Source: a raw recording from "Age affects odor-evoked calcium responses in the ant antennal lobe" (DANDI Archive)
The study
The authors image odour responses in the antennal lobe of living clonal raider ants (Ooceraea biroi) and ask whether odour coding differs between nurse-like ants about two weeks old and forager-like ants about two months old. Ants receive five general odorants, two alarm pheromones or paraffin oil solvent; odours are at 3% or 48%.

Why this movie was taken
It is one recording of that collection, not chosen for what it shows: a 61-day-old worker (clonal line B; ie1-DsRed, ObirOrco-QF2, 15xQUAS-GCaMP6s) given 48% 3-hexanone, a general odorant, triggered from 2.4 to 7.4 s. GCaMP6s reports calcium in Orco-positive olfactory sensory axons in the glomeruli. Right antennal lobe; up is lateral, right anterior. Top row: mean of 4 planes 25-70 µm deep; bottom: mean of 4 planes 85-130 µm deep. Left: fluorescence; right: dF/F against the first 3 volumes (dark grey no change, brighter a rise, black a fall). 40 volumes, 1.21 s apart, 0-47.18 s; 0.385 µm pixels. Only 8 of 33 planes are used, so some glomeruli are missed. Planes are aligned in x and y only; depth shifts can cause flicker or mottling, and bleaching can cause slow dimming.

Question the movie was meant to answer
Does calcium in the antennal lobe change around the odour pulse, and if so where, when and in which direction?

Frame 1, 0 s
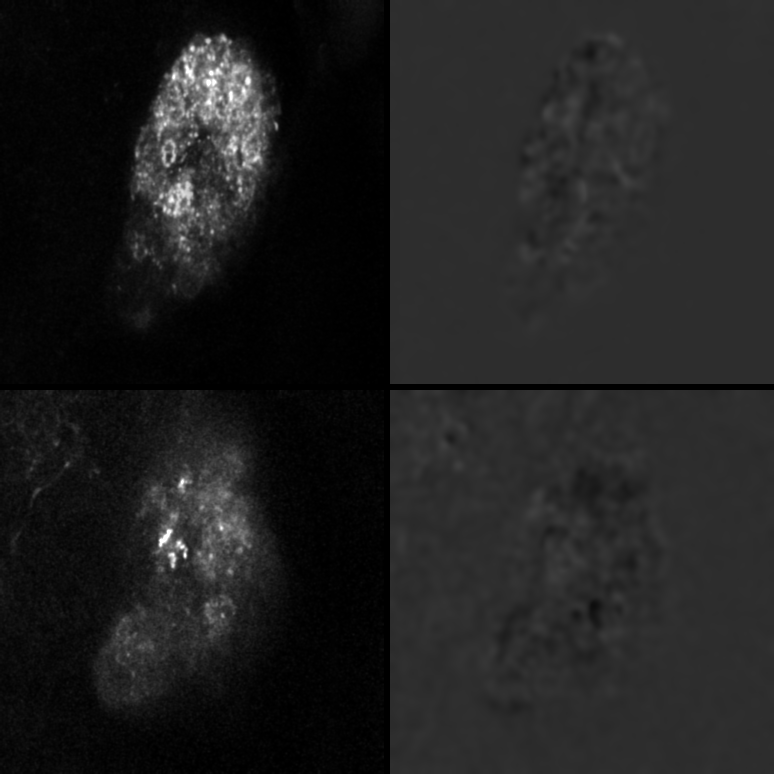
The sensory axons in this right antennal lobe are at rest, before any odour. Each axon comes from an antennal olfactory neuron, in which an odorant receptor and its partner Orco form an odour-gated cation channel. Odour binding depolarises the neuron, spikes travel to the lobe, and calcium enters the terminals to drive transmitter release onto projection neurons and local interneurons. In insects generally, axons sharing a receptor converge on the same glomerulus, so an odour becomes a spatial pattern; clonal raider ants have about 500 glomeruli. Because GCaMP6s is in the Orco-positive axons, the movie reads this input, not the lobe's output.

The shallow planes show densely packed, granular axonal neuropil, brightest laterally. Deeper, the axons fill a more diffuse core and a large rounded compartment at the posterior-medial end, with a few intense clumps nearer the centre. Resting brightness mixes expression with basal calcium, so these clumps need not be active. The dF/F shows only weak, scattered mottling, as expected while this volume is itself part of the baseline. The test is whether strong 3-hexanone, from 2.4 s, recruits a few glomeruli, many or none, and whether any fall below rest.

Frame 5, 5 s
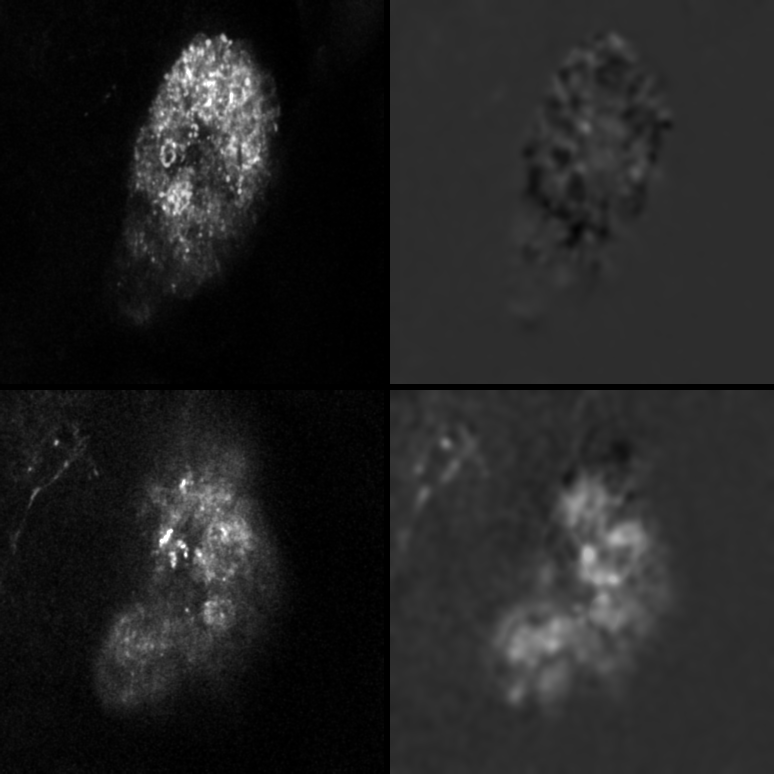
Olfactory axons in the deep lobe are now responding to 3-hexanone with a calcium rise. GCaMP6s signal is near rest as the pulse is triggered, increases modestly in a few anterior patches about a second later, then climbs steeply by 5 s in the central-anterior core, the lateral group and the posterior-medial compartment. The lag probably combines odour travel with GCaMP6s rise time. Patchy, separated peaks suggest that several groups of glomeruli are recruited, as expected if a strong general odorant activates multiple receptor types, though averaging planes blurs their borders. The intense resting clumps hardly change, so they probably reflect high expression rather than activity.

The shallow axons show no coherent rise, only dark mottling, strongest posteriorly and medially. Presynaptic inhibition could lower calcium there, but a depth shift is at least as likely: the lateral deep edge flips from rise to fall within one volume. Fibres outside the lobe nearly double in brightness at 4-5 s and stay bright while that edge reverses, so the same shift explains them poorly; they may carry an odour response, or the ant may have moved when the odour arrived.

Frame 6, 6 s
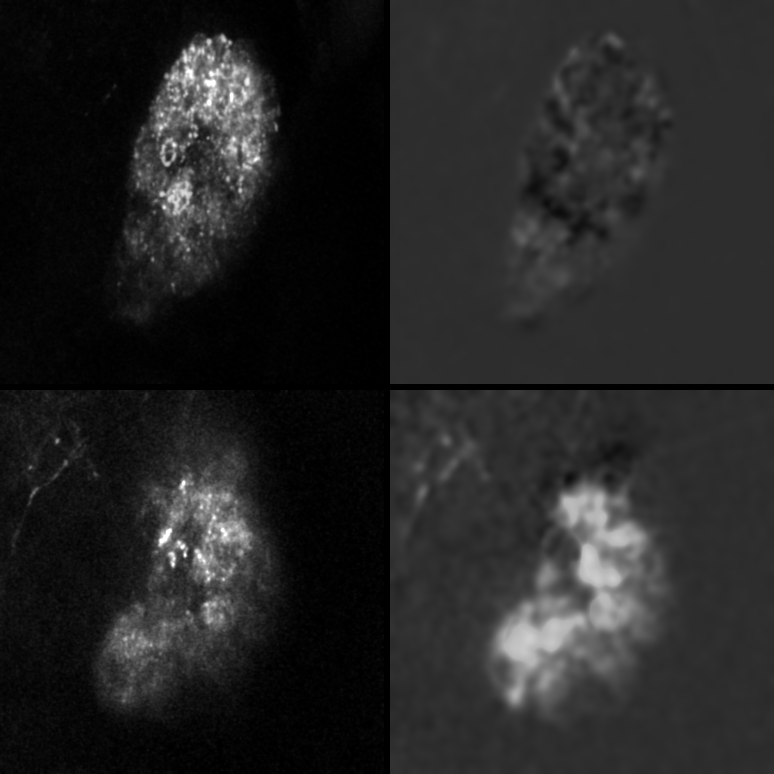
The odour-driven calcium rise in the deep axons is still growing steeply, with 3-hexanone still on. In one volume, GCaMP6s signal climbs strongly at the sites already active at 5 s and now stands out in raw fluorescence too. Neighbouring patches merge in the anterior core and the posterior-medial compartment, and a smaller group joins on the posterior side of the core. Because the early pattern mainly intensifies, the same receptor neurons probably keep firing while calcium builds up and slow GCaMP6s catches up; weaker inputs may be crossing detection. Recruitment is broad but selective: the intense resting clumps and lateral deep edge do not join.

The shallow axons now show a modest rise at their posterior-medial end, probably glomeruli continuous with the active compartment below, while a dark band beside it and most of the lateral neuropil do not rise. Fibres outside the lobe fade slightly but remain well above rest. A short odour response and a passing movement would both look like this, so their origin stays open.

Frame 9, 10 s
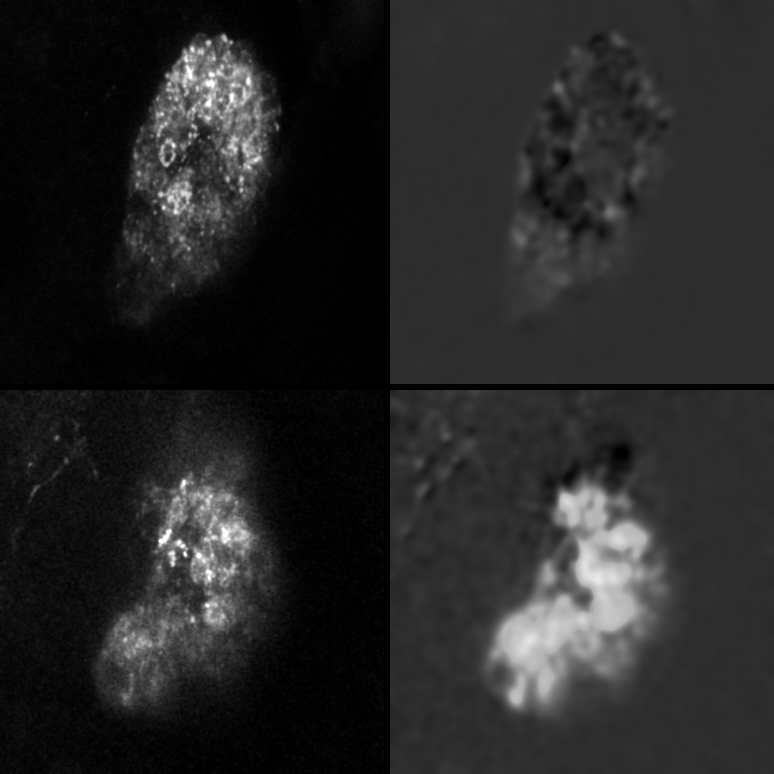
The 3-hexanone response has gone from fast recruitment to a plateau: deep axons gain most of their remaining calcium by 7 s and hold it through 10 s, more than 2 s after the pulse ended. The posterior-medial compartment and the lateral group are flat from 7 s, while the central and most anterior groups still gain a little. The rounded group at the medial side of the anterior core, weaker than its neighbours at 6 s, matches them by 7 s. Active groups reach half of their plateau between about 4.9 and 5.6 s, less than one volume apart, so no input can be called late. No active region clearly decays yet, probably because odour lingers around the antenna or receptor neurons keep firing; slow GCaMP6s decay adds to this. Spread has largely stopped, and the intense resting clumps remain unrecruited, so the pattern is still selective.

The shallow posterior-medial axons keep their modest rise. The lateral deep dip fluctuates between volumes, which favours movement. Outside fibres have faded most of the way to rest and now show paired rises and falls, so at least some displacement affects them. The shallow dark band persists, so neither drift nor inhibition is excluded there.

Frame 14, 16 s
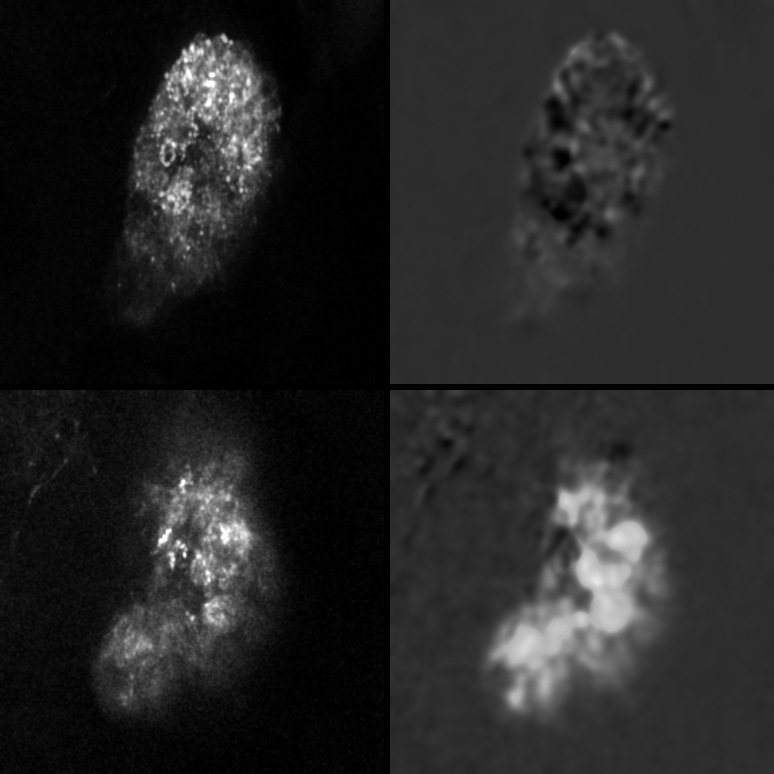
The deep axons are now recovering from 3-hexanone at different rates, so the odour pattern is narrowing. Calcium falls by roughly a fifth in the posterior-medial compartment, where the merged active area breaks into separate peaks by 16 s; the central core has lost about 15%, and the lateral group slips slightly. The medial group keeps its plateau. The most anterior group is even brighter than at 10 s, almost 9 s after the pulse ended, although a small depth change may add to that gain. GCaMP6s usually decays within a few seconds, so slow indicator alone is unlikely to explain this; odour may still be bound or lingering at the antenna. In flies, intense pulses leave receptor neurons firing after offset, and presynaptic GABA receptors shorten the response at their terminals (PMC4994068). Since all these neurons face the same odour decline, the persistent inputs may have more sensitive receptors, adapt less or receive weaker presynaptic inhibition.

The shallow posterior-medial rise fades alongside the deep compartment, supporting a shared source. The shallow dark patches show no matching recovery while the shallow lobe as a whole keeps its brightness, which fits local drift better than bleaching or brief inhibition.

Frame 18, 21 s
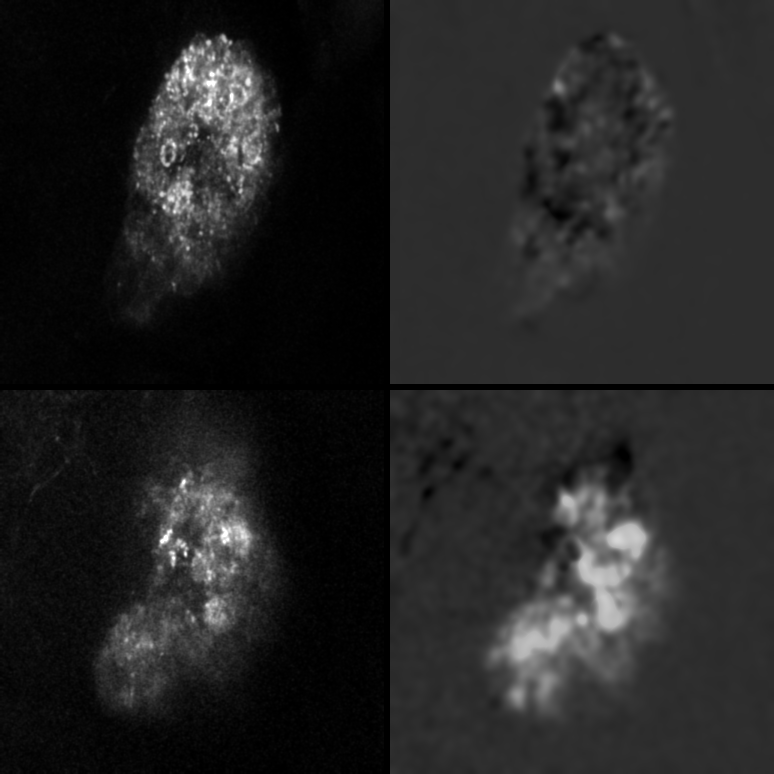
The deep sensory axons keep recovering, and the decline is now strong across most of the anterior core. Calcium in the central core and the posterior-medial compartment falls by about 30% from 16 to 21 s, and the lateral group loses over a third. The medial group, still broad and near plateau at 16 s, shrinks to a narrower peak. The most anterior group loses only about a tenth. This gradual loss, still incomplete more than 13 s after the pulse, fits receptor neurons whose drive wanes as residual 3-hexanone clears; slow calcium extrusion from the terminals could also contribute. Response size does not set the order: the central core was brighter than the most anterior group at 10 s and is now clearly dimmer.

The lateral deep edge and the area around the intense clumps fall below rest, but both fluctuate between volumes, so movement explains these dips better than odour-evoked inhibition. The fibres outside the lobe have sunk below rest while the shallow lobe keeps its brightness, so general bleaching is not the cause. The shallow posterior-medial axons stay only slightly above rest.

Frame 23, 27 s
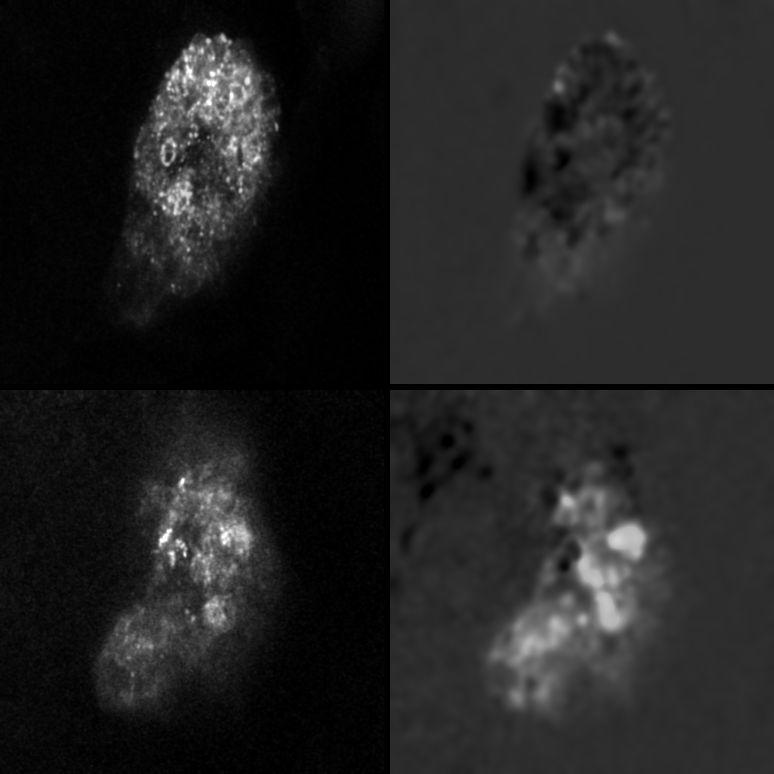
The deep sensory axons keep losing calcium slowly, but the strongest inputs still have not returned to rest almost 20 s after the pulse. GCaMP6s signal falls by over a fifth in the posterior-medial compartment, whose bright ridge becomes a dim, patchy remnant, and the lateral group keeps fading around one small peak. In the core, the central and medial groups shrink and separate, losing about 15-20%, while the most anterior group declines by only about a tenth. Such staggered recovery strengthens the case for differences between inputs, in sensitivity to residual 3-hexanone, in adaptation or in calcium clearance. A higher starting point is not enough to explain it, because the central core peaked at least as high by 10 s and has lost half of that.

The shallow posterior-medial rise is now small. Dips beside the intense clumps and along the shallow posterior edge still change between volumes. Fibres outside the lobe have almost vanished although the shallow lobe keeps its brightness, so they have probably left the imaged depths rather than bleached; a loss of calcium in them is not excluded. None of this supports lasting inhibition.

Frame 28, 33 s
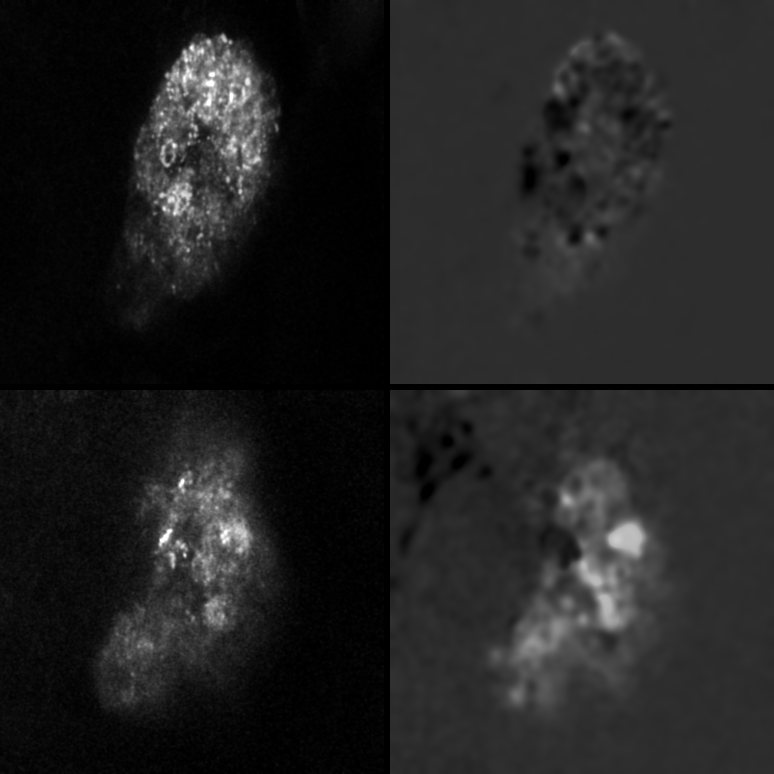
The deep sensory axons are still drifting back toward rest, and by 33 s, about 25 s after the pulse, one input clearly outlasts the rest. GCaMP6s signal in the central and medial core groups falls by over a fifth, from plateau-like patches to a narrow, moderate ridge, and the posterior-medial compartment loses about a third. The most anterior group loses only about 5%, even as its neighbours fade. Its receptor neurons may be the most sensitive to residual 3-hexanone or the slowest to adapt, or their terminals may clear calcium slowly. The remaining pattern is therefore a narrowed version of the original one, with no new deep group recruited.

The lateral deep edge dips at 29 s and lies above rest at 33 s, while dark spots beside the intense clumps and in the shallow neuropil change in the same volume. Such a simultaneous change across depths points to tissue movement, not renewed odour input or inhibition. The shallow posterior-medial axons are almost at rest.

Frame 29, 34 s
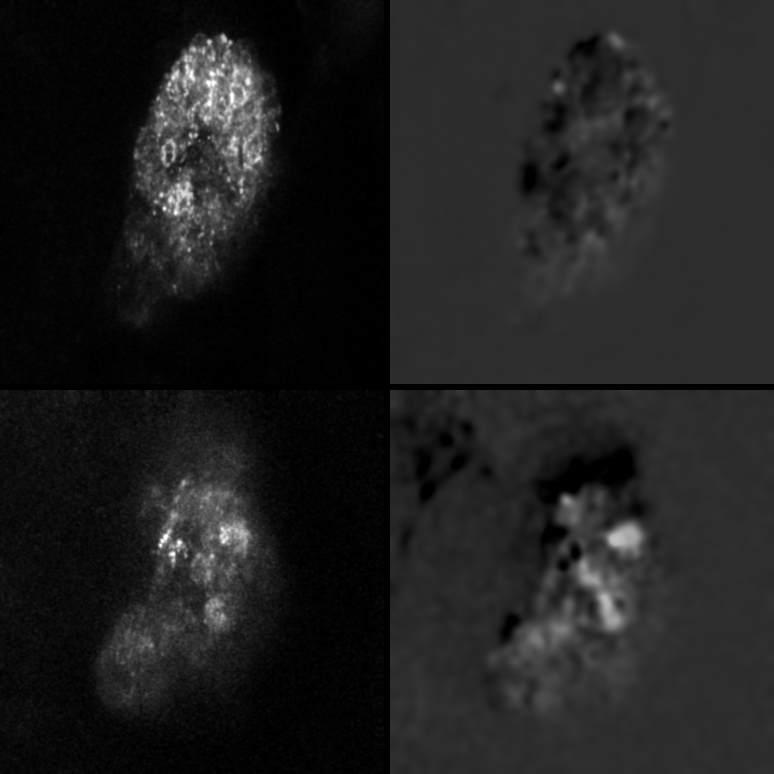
The lobe most likely shifted in depth here; the sensory axons probably did not change their odour response. Within one volume, the lateral deep edge switches from slightly above rest to far below it. The raw GCaMP6s signal changes structure as well as brightness: the lateral deep neuropil retracts, and the intense resting clumps, which never joined the response, now appear partly as a beaded strand. Calcium loss would dim the terminals without rearranging them, and the shallow lateral edge gains paired dips and rises at the same moment. This makes odour-evoked inhibition an unlikely cause of the new dips.

The most anterior group and the central-medial ridge keep their places through this shift, about 27 s after the pulse, but the anterior signal drops by about a third at a stroke and the ridge also dims. The posterior-medial compartment loses over half of its remaining rise and looks more even. Drops this large, in the same volume as the structural change, probably come mostly from movement, so they cannot be read as faster recovery.

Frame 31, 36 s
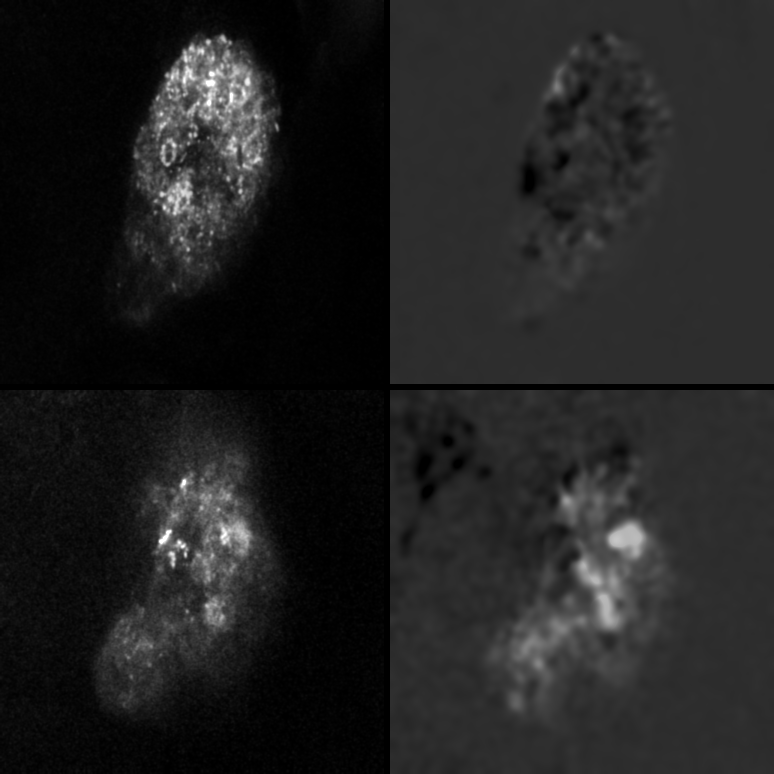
The sensory axons return close to the pattern they had before the 34 s disturbance, so that brief change was almost certainly tissue movement. The lateral deep dip halves within one volume and is nearly gone by 36 s, and the intense resting clumps regain their compact form. Synaptic inhibition could lift this fast, but it would not reshape axons and then restore them.

With the lobe back near its earlier depth, the posterior-medial compartment again shows a patchy calcium rise, about twice as strong at 35 s as at 34 s and unchanged at 36 s. Its terminals therefore had not suddenly recovered, and the rebound is not a second odour response. The most anterior group regains its outline and climbs back to about 85% of its 33 s level, so much of its drop was also movement; the remainder could be slow recovery or an incomplete return in depth. It and the central-medial ridge still hold calcium above rest almost 29 s after the pulse, probably through lingering 3-hexanone, slow adaptation or slow calcium clearance.

The dim fibres outside the lobe and the shallow posterior dark patch do not recover. The shallow lobe as a whole has lost almost no brightness, so lasting local displacement fits better than bleaching.

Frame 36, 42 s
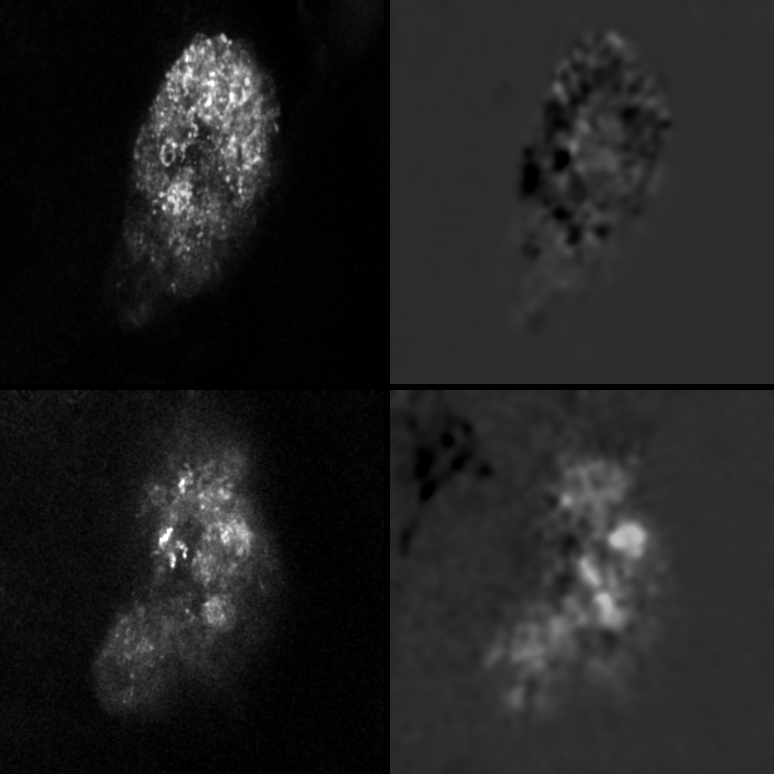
The deep sensory axons are in the slow tail of their response, still holding calcium above rest almost 35 s after the 3-hexanone pulse. GCaMP6s signal declines only slightly: the central-medial ridge thins into two narrow peaks, and the posterior-medial compartment is a little fainter and patchier. The most anterior group keeps its place and nearly all its strength. This unequal tail fits residual odour still driving the most sensitive receptor neurons, or slow calcium clearance in particular terminals; calcium imaging alone cannot separate the two.

The lateral group shows a broad, modest rise once the remaining dips at its edge vanish by 38 s, then stays nearly level. Its edge, which did not respond to the odour, rises above rest in the same volumes. Depth position therefore probably contributes much of this rise, and it is weak evidence for sustained activity or new recruitment.

The shallow axons show stronger, finely mixed rises and dips that vary between volumes, which fits small displacements of granular neuropil better than a late response or inhibition.

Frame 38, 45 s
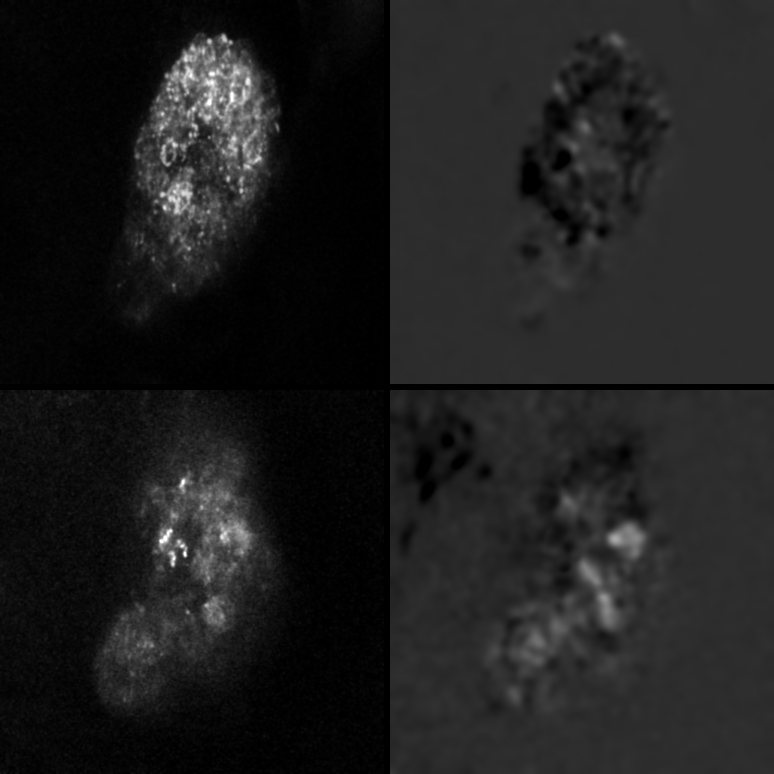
The lobe has probably shifted in depth again, so most of this interval's abrupt signal loss need not be calcium leaving the axons. The broad lateral rise collapses to a small peak by 44 s, and its edge falls below rest by 45 s. Meanwhile the deep lateral neuropil loses its granular texture and the intense resting clumps look beaded, much as they did at 34 s. In the shallow axons, a dip at the lateral tip appears at 44 s and is gone by 45 s, too erratic for odour-evoked inhibition.

The most anterior group and the central-medial ridge keep their places above rest, about 38 s after the pulse, so their lingering calcium still looks real. Both lose nearly half of their signal between 42 and 45 s, far faster than over the preceding ten seconds. That abruptness, together with the change in texture, points to movement more than to sudden recovery. The posterior-medial rise also roughly halves and changes its pattern with the shift.

